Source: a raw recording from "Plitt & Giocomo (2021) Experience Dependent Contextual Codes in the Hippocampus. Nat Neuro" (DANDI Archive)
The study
Head-fixed mice ran virtual linear tracks whose appearance could be blended between two extremes (morph 0 to 1), during two-photon imaging of hippocampal CA1. Groups differed in which blends they saw in training; the study asks how prior experience shapes CA1 representations of position and context.

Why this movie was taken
It is one of many session recordings, not chosen for its content, and may be uneventful. Awake male mouse F1 (CaMKII-cre), frequent morph group (all blends equally often). GCaMP6f in excitatory neurons of the CA1 pyramidal layer, imaged through a cannula, brightens as calcium rises. Left: fluorescence. Right: same field, rise above each pixel's clip median divided by local noise; fine speckle is noise. 140 frames, 0-44.95 s, about 0.32 s each (5 raw frames averaged, aligned, smoothed over neighbouring frames), so fast events are blurred. A cell bright for most of the clip may look dark on the right. Scale not recorded. Lap 65 (morph 0.75) 2.8-29.0 s; between laps until lap 66 (morph 0) at 33.4 s, continuing past the end. Reward 9.9 s (279 cm); licking 9.8-20.7 s; nearly stationary about 10-20 s, otherwise mostly running.

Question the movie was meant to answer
Which cells in the field become active, and when, relative to track position, running, stopping, reward and the change of track?

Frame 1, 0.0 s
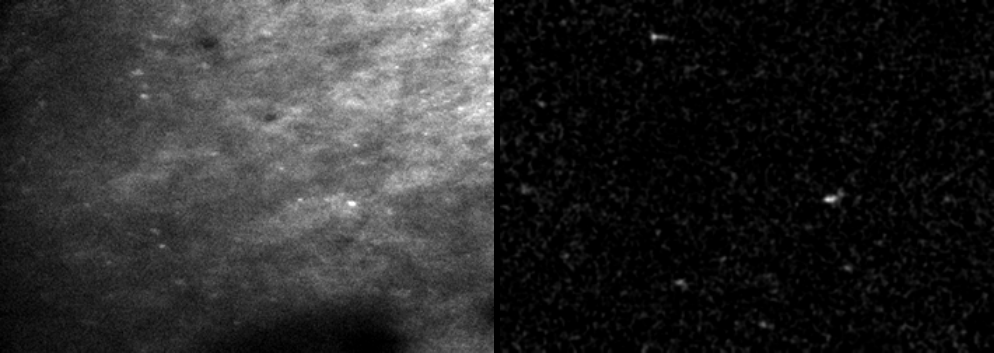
The field lies in the CA1 pyramidal layer, where excitatory neurons express GCaMP6f. When a cell fires a burst, calcium enters through voltage-gated channels and the indicator brightens within tens to hundreds of milliseconds, then fades over roughly a second, so each flash reports recent spiking rather than single spikes. In other CA1 recordings, many of these cells are place cells: CA3 and entorhinal inputs, gated by local inhibition, drive each one in a limited stretch of track, and a change of context can alter which cells fire (remapping). Here the mouse is between laps, about to run the morph 0.75 track, stop around reward, then enter morph 0, so the cells' firing can be compared across position, behaviour and context.

At this moment population activity is sparse. One compact source is clearly above its own baseline, with a fainter patch beside it, and a second, elongated source is active some distance away; a few others barely exceed noise. The strongest rises in raw fluorescence well beyond the flicker of quiet sites, so it is probably real calcium, perhaps in a soma or a thick dendrite; the steadily bright spot beside it is a different structure. Most of the layer shows only diffuse baseline fluorescence, from dim cells and neuropil. A single frame cannot show whether these events are starting or decaying, and no place tuning can be assigned yet.

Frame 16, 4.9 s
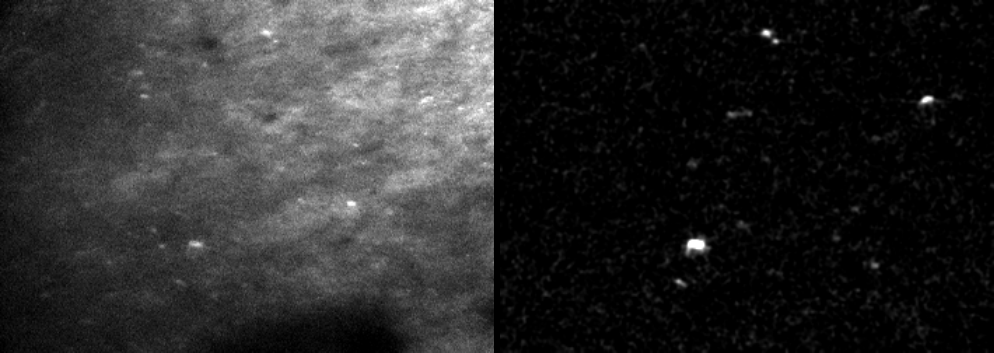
CA1 activity shifts from a near-silent gap between laps to a changing succession of active cells as lap 65 begins. The source active at 0.0 s was decaying and is gone by 1.3 s. One cell rises from that time, about 1.5 s before the lap starts, and stays bright until about 3.6 s, so its firing cannot be attributed solely to entering the morph 0.75 track.

Just after lap onset, several sources brighten almost together, most peaking near 3.2 s; they include a compact source with a thin process and a separate neurite-like strand. The strongest holds through about 4.2 s and has faded by 4.9 s. By then other cells have taken over, including one soma-sized source clearly visible in raw fluorescence. This turnover is what place cells would produce as excitatory drive selects different neurons along the track, though track appearance or the mouse's acceleration could contribute, particularly to the joint rise at lap onset. Tissue movement is a poor explanation, since the field's fixed structures stay in place and in focus; one lap cannot decide among the others.

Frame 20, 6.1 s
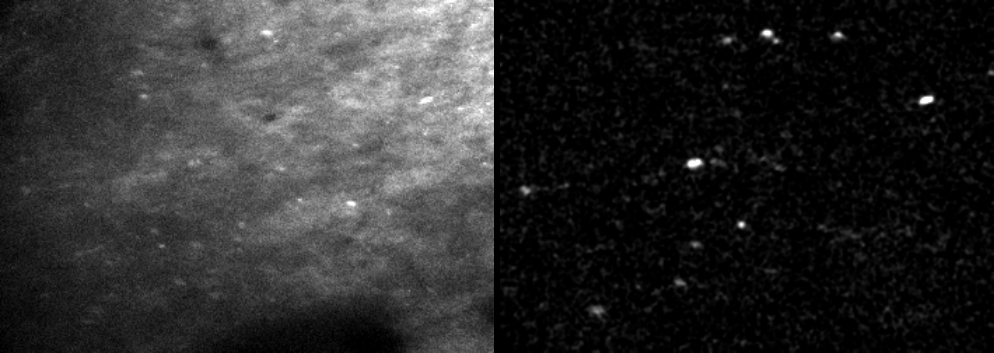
The active set in CA1 keeps turning over as the mouse advances along the morph 0.75 track. The soma-sized cell that dominated at 4.9 s dims steadily and is nearly at baseline by 6.1 s, and its spot also disappears from raw fluorescence. A fade over about a second is expected once a cell stops bursting, as pumps clear its calcium and GCaMP6f releases what it had bound.

While it fades, a second cell climbs from barely detectable to strong by 5.5 s and stays bright. A smaller source, perhaps a process or a soma clipped by the focal plane, peaks around 5.5-5.8 s and is already weakening. Two weaker sources join later.

Other cells do not switch: one remains strongly active throughout, also in raw fluorescence, and a neighbouring pair persists. These staggered, opposite changes argue against tissue movement and fit overlapping place fields of different lengths, though elapsed time or running speed could also order the firing.

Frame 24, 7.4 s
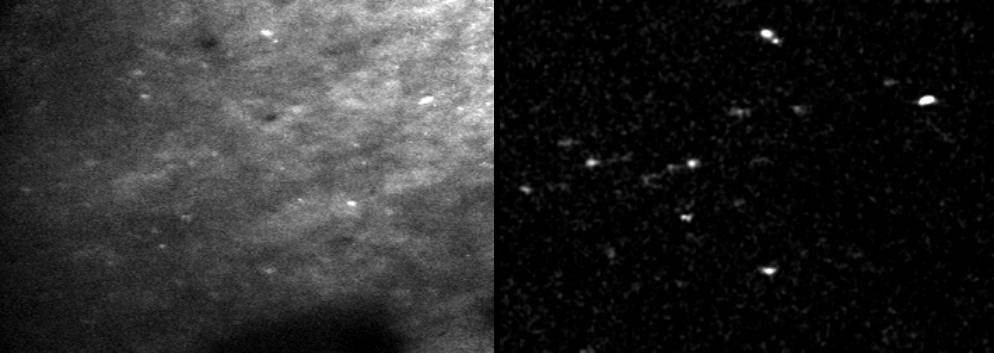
CA1 passes its activity to another set of cells as the mouse runs on toward the reward, which is still about 2.5 s away. The cell that climbed at 5.5 s holds until about 6.8 s and then weakens, while a compact source near it halves by 6.5 s and is almost gone by 6.8 s. At least three others rise: two climb from near 6.8 s and strengthen through 7.4 s, one of them having flickered briefly at 3.9 s, and a third follows from 7.1 s. A source with a thin, curved process peaks at 6.5-6.8 s, and one beside the persistently active cell peaks around 6.8-7.1 s and is already fading. That persistent cell and the neighbouring pair stay active, so the turnover is selective.

Several active cells show thin extensions, probably dendrites lying in the focal plane and filled with calcium as spikes spread back from the soma. The faint branched process beside the weakening cell brightens as that cell dims, so it may belong to another neuron. Such staggered bouts still fit overlapping place fields, but one pass cannot separate position from time or speed.

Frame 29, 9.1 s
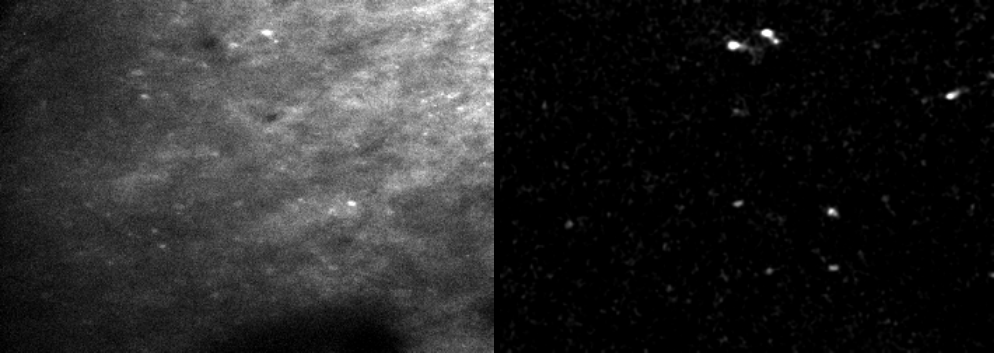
CA1 turns over almost its whole active set as the mouse covers the last stretch before reward. The long-active cell finally stops: it weakens sharply at 8.1 s and by 8.4 s only a trace is left. An elongated source a short distance away rises as it fades, strong by 8.7 s. It is the same site that fired before lap 65 began, so one source can be active both off the track and near the reward zone, perhaps through two fields or a drive shared by both settings. The neighbouring pair stays bright and in place, so this is a handover between sources, not tissue shift.

Most cells that rose around 7 s also fade, while one cell bursts briefly, climbing sharply at 7.8 s and declining from 8.4 s. The branched process peaks at 8.1-8.4 s, after the cells beside it have dimmed, strengthening the idea that it belongs to another neuron.

From 8.4-8.7 s new cells appear, the strongest beside the pair and now visible in raw fluorescence. They rise before reward delivery, so reward itself cannot have started them. Place fields near the reward site, anticipation or the slowing of the mouse remain possible.

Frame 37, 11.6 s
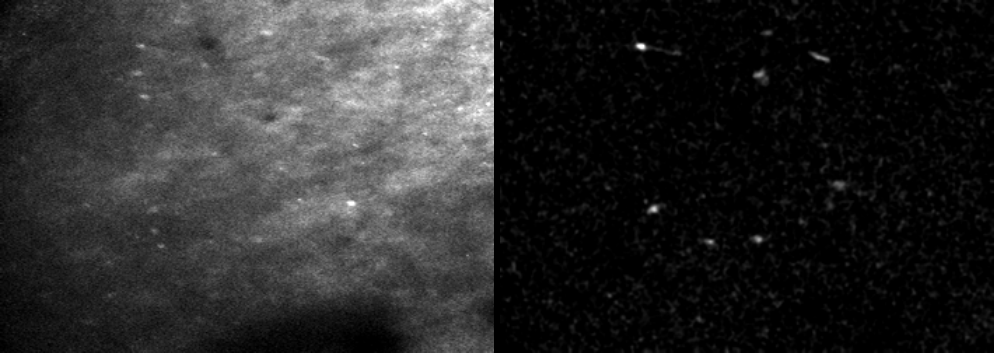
CA1's running sequence winds down as the mouse reaches reward and stops, and a different set of sources then becomes active together. The strong cell beside the long-active pair still holds at 9.7 s, dims at 10.0 s and is nearly gone by 10.7 s. The pair also fades, its smaller member by 10.7 s and the larger one to a weak trace by 11.6 s, so its long activity ends with running rather than starting with reward. Loss of place or speed-related drive would explain both.

One compact source appears around reward, peaks near 10.7 s and then weakens. Another, with a thin process extending from it, rises from 10.7 s and is strong by 11.3 s; the process is probably its dendrite. By then several more sources are up, including an isolated neurite-like strand.

The process-bearing source and the strand also lit together just after lap 65 began, so part of this group had already fired as a set when the mouse was running. That favours a shared drive, or processes of connected or related cells, over a signal tied to reward alone. In other recordings, resting CA1 shows synchronous calcium events, a significant fraction of them coinciding with sharp-wave ripples (PMC9640218), but these frames are too slow to show ripples. The field's fixed structures do not change focus on stopping.

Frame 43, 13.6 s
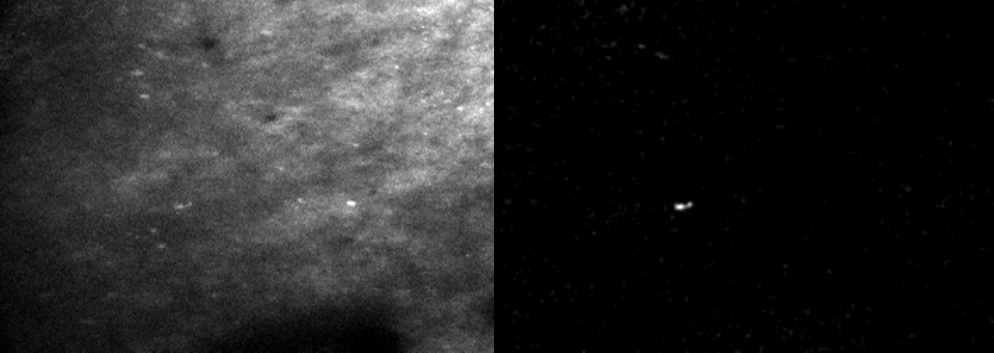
CA1 falls almost silent while the mouse stands still, and then a single new source fires strongly. The sources that came up together around 11.3 s also fade together. The isolated strand and most of the others are weak by 12.3 s and only traces by 12.6-12.9 s, and the compact source with the thin process lasts longest. No new cell clearly joins during this decline, so it probably reflects calcium clearing after a brief shared bout of firing.

The mouse keeps licking throughout, so licking alone does not sustain these cells. The whole field, even its dark margin, dims by about 5% around 13.6 s, so weak transients could be hidden there and the silence is slightly overstated.

At 13.3 s a two-lobed source appears faintly, and by 13.6 s it is strong and visible in raw fluorescence despite that dimming. It lies beside an earlier post-reward source but is distinct from it. The lobes rise together, so they may be one neuron's soma and dendrite, or two neighbours. With position unchanged, this late onset suggests internally generated firing, possibly during a ripple, though place-related firing during rest remains possible.

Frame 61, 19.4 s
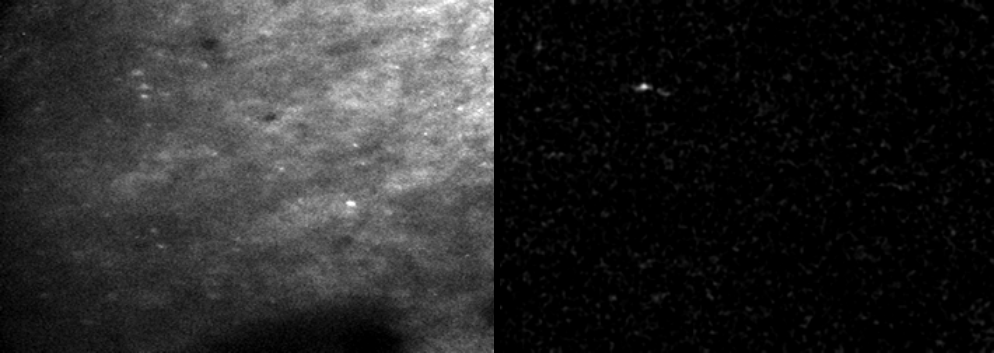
CA1 settles into its quietest stretch so far while the mouse stands and licks, until one source fires near the end of the stop. The two-lobed source peaks at 13.9 s and is almost gone by 15.5 s. The lobes rose together but the smaller clears first, down to about a third of its peak at 14.6 s when the larger still holds about two thirds. That fits a dendrite emptying faster than its soma, but also two neighbours with bursts of different size. At 14.2-14.6 s the process-bearing source from the post-reward group brightens again, weakly, and the neurite-like strand with it; both are faint or gone by 15.5 s. The two have now risen together more than once, here without a new reward or movement, so they probably share a drive.

From 15.5 to 18.4 s no strong transient occurs, only weak flickers. Licking continues, so it is not enough to drive visible activity here. Loss of running-related drive probably leaves most cells below burst threshold, but ripples with only a few spikes per cell could go undetected.

By 19.1 s a compact source is active, with a faint neighbour, and a matching new spot appears in raw fluorescence. It precedes the approximate return to running at 20 s, so it may reflect movement preparation, the first small movements or internally generated firing; one event cannot decide.

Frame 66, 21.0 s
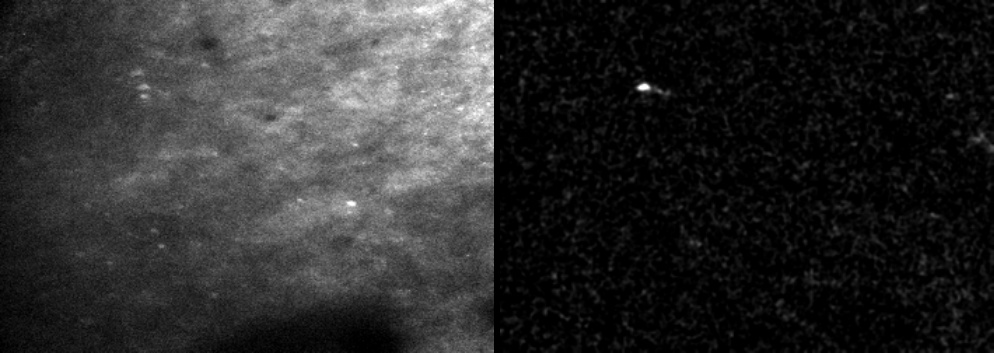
One CA1 source keeps firing as the mouse goes from standing to running, while most of the layer has not yet re-engaged. The compact source that began before 19.4 s dips slightly at 19.7 s, then climbs to its strongest at 20.4-20.7 s and is still bright at 21.0 s, matching a bright spot in raw fluorescence. Regrowth after the dip means new calcium entry, so this is probably a second bout of spiking rather than decay of one burst. Because it started before running, movement cannot have triggered it, though running-related drive may have strengthened it; a place field here could do the same.

Its elongated neighbour rises with it but weakens sooner, by 21.0 s. It may be a dendrite, where thin calibre speeds calcium clearance, or a separate cell.

At 21.0 s a faint, diffuse patch appears near the field edge. Background flicker grows as running resumes, so tissue motion may explain it. No broad running sequence is visible yet.

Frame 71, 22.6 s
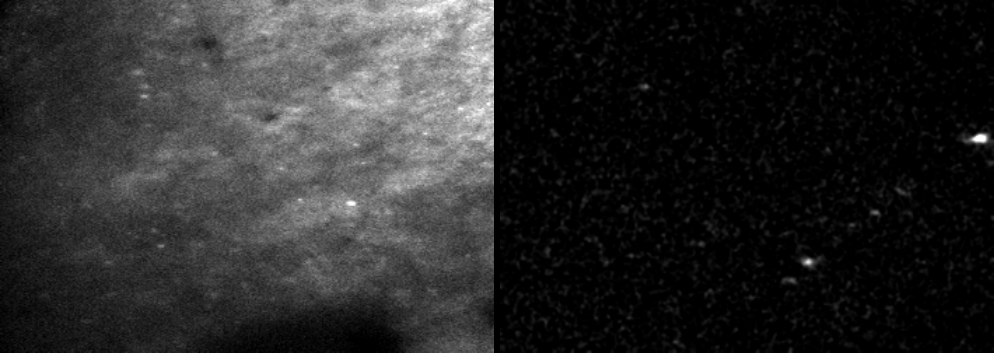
CA1 re-engages as the mouse runs on past the reward site, with activity passing from the cell that bridged the stop to a new set. That compact source fades steadily from 21.3 s to a trace by 22.6 s, and its raw spot dims with it. Firing that began at rest therefore does not continue through the run. Leaving its place field or losing a rest- or start-related drive would both explain this.

As it fades, the faint patch at the field edge becomes a strong, compact source by 21.7 s and holds through 22.6 s. That sustained rise in one place makes calcium entry more likely than the tissue motion I suggested. A small source is weakly active around 21.3-21.7 s and then fades, while another, with a dimmer neighbour, climbs from 21.7 s to strong at 22.3 s. Two weaker sources join by then.

These staggered onsets resemble the earlier running sequence, though with few cells so far. They fit successive place fields along the track, but rising speed or time since the stop could also order them.

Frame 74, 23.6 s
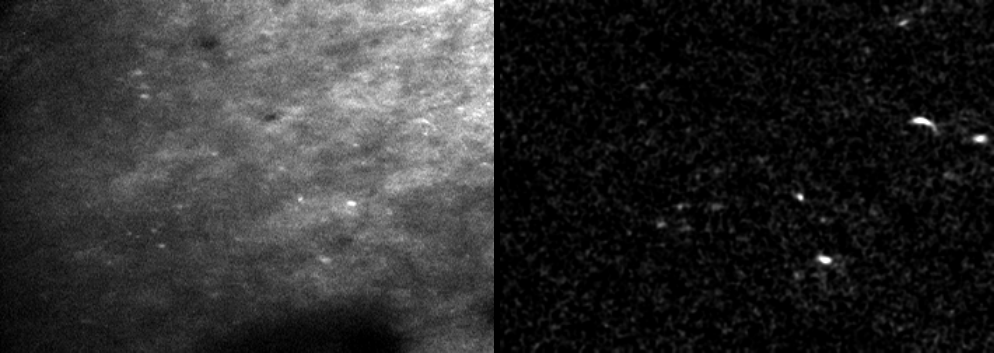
CA1's second running sequence gains cells as the mouse runs on through the rest of lap 65. The compact cell that was strong at 22.6 s dims at 23.0 s and is nearly gone by 23.3 s. A separate source close by is then just appearing, and by 23.6 s it is strong and also visible in raw fluorescence. Since the field-edge cell stays in place, this is one source succeeding another rather than tissue shift. Adjacent cells need not share a place field in CA1, so their closeness says little about their tuning.

An arc-shaped source also switches on by 23.3 s and brightens by 23.6 s, with a matching curve in raw fluorescence. It may be the cytoplasmic rim of a soma, because GCaMP6f is largely excluded from the nucleus, or a curved dendrite. A smaller source rises alongside it, and another appears by 23.6 s. The edge cell, active since about 21.7 s, is only starting to weaken.

Overlapping bouts of different lengths fit successive place fields beyond the reward site, but the near-simultaneous onsets could also reflect a change in speed.

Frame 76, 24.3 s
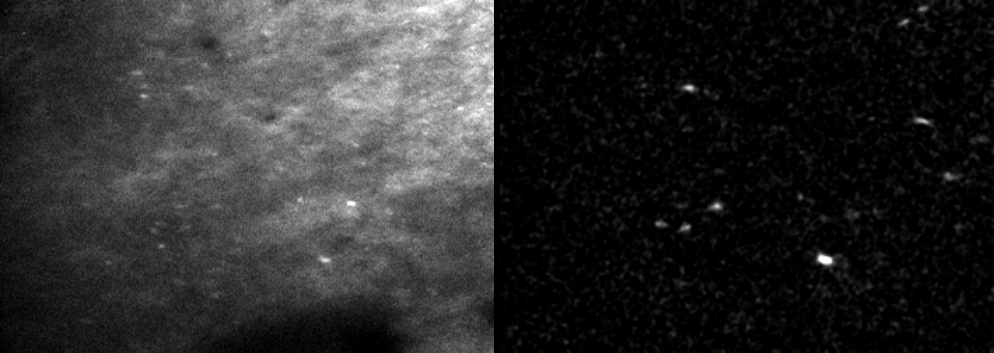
CA1 moves another step through its second running sequence, with some cells finishing as others start. The field-edge cell ends its roughly two-second bout, clearly dimmer at 23.9 s and almost at baseline by 24.3 s. The small source that rose with the arc also fades. The arc itself holds at 23.9 s and then dims, its thin tail disappearing before the thicker part. A thin dendrite or rim could clear calcium faster, but a weaker signal there would also sink into noise first.

The cell that came on at 23.3-23.6 s stays strong and brightens in raw fluorescence, so it is probably still spiking. Three neighbouring sources, barely detectable at 23.6 s, climb over the same interval; they may be separate cells or parts of one neuron. Another source appears abruptly at 24.3 s, with only a faint raw match.

These opposite changes continue during running without a new reward, which suits successive place fields, though speed and elapsed time remain alternatives.

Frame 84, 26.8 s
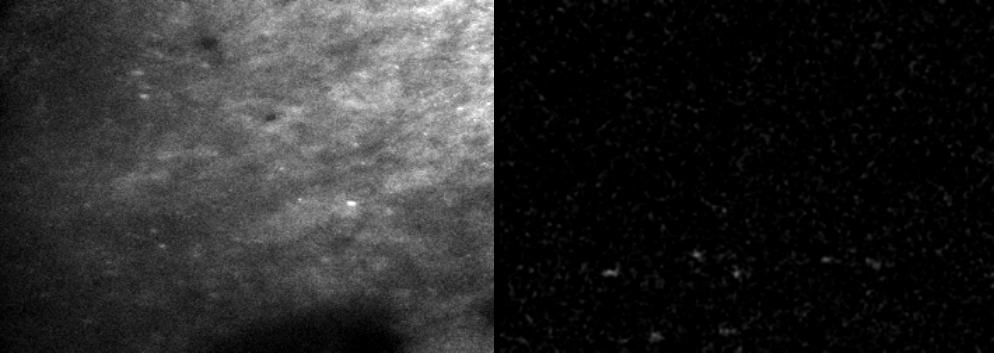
CA1's second running sequence thins out almost to silence before lap 65 ends, although the mouse is still mostly running. The dominant cell stays strong through 25.5 s, shrinks at 25.9 s and leaves only a trace by 26.5 s, its raw spot disappearing too. That ends a bout of nearly three seconds, too long for decay from one brief burst, so its spiking was probably sustained.

The source that switched on at 24.3 s peaks by 24.6 s and is weak by 25.2 s, when a small source near it is briefly visible. Of the three neighbouring sources, one brightens while the other two fade, then declines over about a second. Their divergence favours separate cells over parts of one neuron.

By 26.8 s only several weak, scattered sources are rising. The recorded speed averages 16 cm/s over 24-26 s and is back to 25 cm/s in the next two seconds, so slowing does not account for the lull, and running alone does not keep many cells visibly active here. The field's fixed structures also stay in place and as bright as usual, so the quiet is probably neural; few imaged cells may have fields on this stretch.

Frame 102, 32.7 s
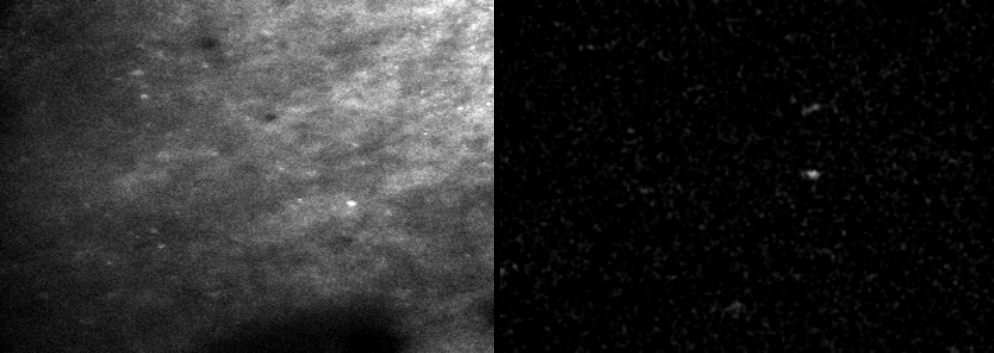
CA1 ends lap 65 with a few separate bouts, falls nearly silent between laps, and starts firing again just before lap 66. The weak sources at 26.8 s do not build into strong transients. Instead, one compact cell beside a dark, vessel-like spot is active by 27.8 s and strong from 28.1 to 30.1 s, with a matching new spot in raw fluorescence. It starts before the lap ends at 29.0 s and stays bright past it, so leaving the track cannot have triggered it; an end-of-track field is possible, with some of the later signal being calcium decay.

Two other sources peak around 28.8-29.1 s, one of them at the field edge, and both are largely gone by 30.1 s. Meanwhile another cell, barely up at 28.8 s, is strong by 29.4 s, also in raw fluorescence, with a weaker neighbour. Its onset coincides with the lap's end and may reflect the change of scene.

Only traces of these remain by 31.0 s. The gap is not quite empty: two modest transients follow, peaking near 31.4 and 32.0 s. At 32.7 s a compact source and a fainter elongated one appear. All precede the morph 0 track, so its appearance cannot have started them; internal drive, anticipation or running, which continues at 12-15 cm/s, could.

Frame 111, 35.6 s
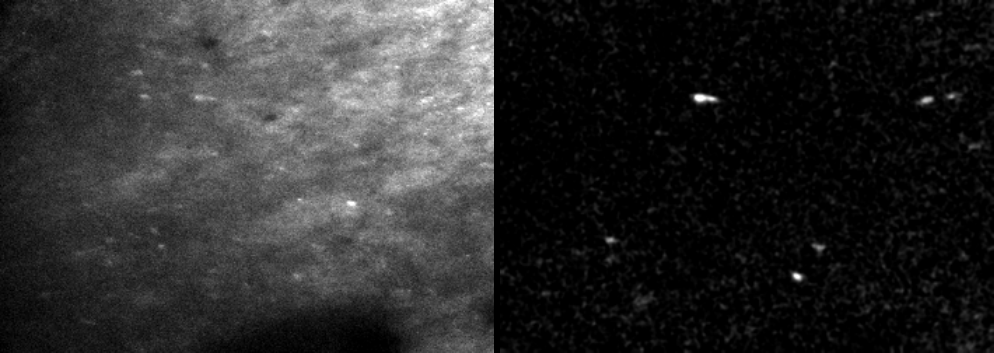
CA1 opens the morph 0 lap with a small set of strong, sustained bouts, while the two sources from the gap drop out. Those two are fading by 33.0 s and gone by 33.6 s, so their firing does not carry onto the track.

A compact cell is faintly up at 33.0 s, strong by 33.6 s and still bright at 35.6 s, with a raw match. Its onset nominally precedes the lap start, but smoothing across frames blurs the order, so the new scene could have triggered it. At 33.6-34.0 s a few elongated sources that flashed together at the start of lap 65 reappear in the same places, now faint and near noise; a signal tied to starting a lap, on either track, would explain that.

Between 33.6 and 34.3 s a two-lobed source and a distant compact one switch on, both visible in raw fluorescence. The distant one is the long-active cell of lap 65. There it began near 60 cm; here it fires within the first 35 cm and weakens by 35.6 s, so its preferred place differs between these two passes. The two-lobed source peaks near 34.9 s and eases, its smaller lobe more; they may be soma and dendrite, or touching cells. By 35.6 s weaker sources are joining.

Early-track place fields fit this, with cues, time or speed as alternatives. A shifted field would be expected of remapping, but one lap per morph cannot demonstrate it.

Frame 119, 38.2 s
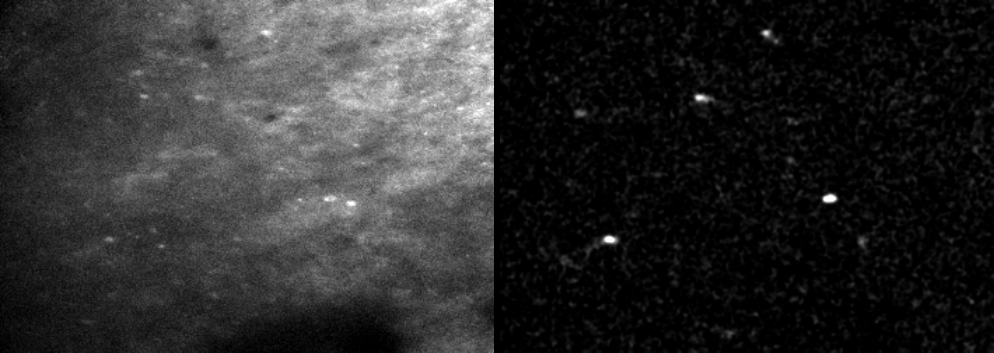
CA1 moves to the next step of its morph 0 sequence, with the early-lap cells dropping out and a few others starting strong bouts, several of them at sites already active on or before lap 65. The compact cell still bright at 35.6 s fades by 35.9 s and is gone by 36.5 s. A weaker source nearby peaks at 35.9 s and then subsides, as do the distant sources, while the elongated source brightens again around 36.5 s and stays strong to 37.2 s before dimming, its thin extension first.

As these end, a cell is faint at 36.5 s, strong by 36.9 s and still bright at 38.2 s. It occupies the site that was active before lap 65, so it has fired both between laps and on the track. A matching spot appears in raw fluorescence beside a constantly bright one. Another source, weakly active at 35.6 s, dips almost to baseline at 36.9 s, then is strong by 37.8 s, so this is renewed calcium entry. The faint strand beside it at 38.2 s is perhaps a dendrite. The touching pair that was long active in lap 65 also returns, flickering at 36.5 s and rising again by 38.2 s.

Such repeated firing could mean weak input near a field's edge before stronger drive inside it. Speed or time could also produce this order.

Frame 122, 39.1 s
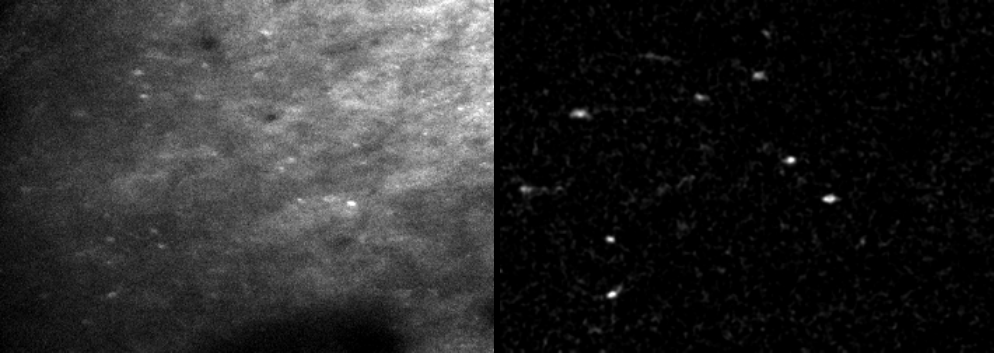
CA1 recruits a new group of cells about five to six seconds into the morph 0 lap, while the cells from the previous step decline at different rates. Two sources barely detectable at 38.2 s strengthen, one clear by 38.5 s and the other by 38.8 s. A third, not evident at 38.2 s, is faint at 38.5 s and strong by 38.8 s, with a small matching spot in raw fluorescence. A weaker source joins at 38.8 s, and by 39.1 s another appears with a thin extension, probably its dendrite.

The cell strong since 36.9 s holds to 38.8 s and only then dims, whereas two others fade from 38.5 s. The twice-active source shrinks steadily and its strand is lost by 38.8 s, before the compact part. This fits a dendrite, though its fainter signal would also reach noise first.

Several onsets within about 0.6 s could mean clustered place fields or a shared drive such as a speed change.

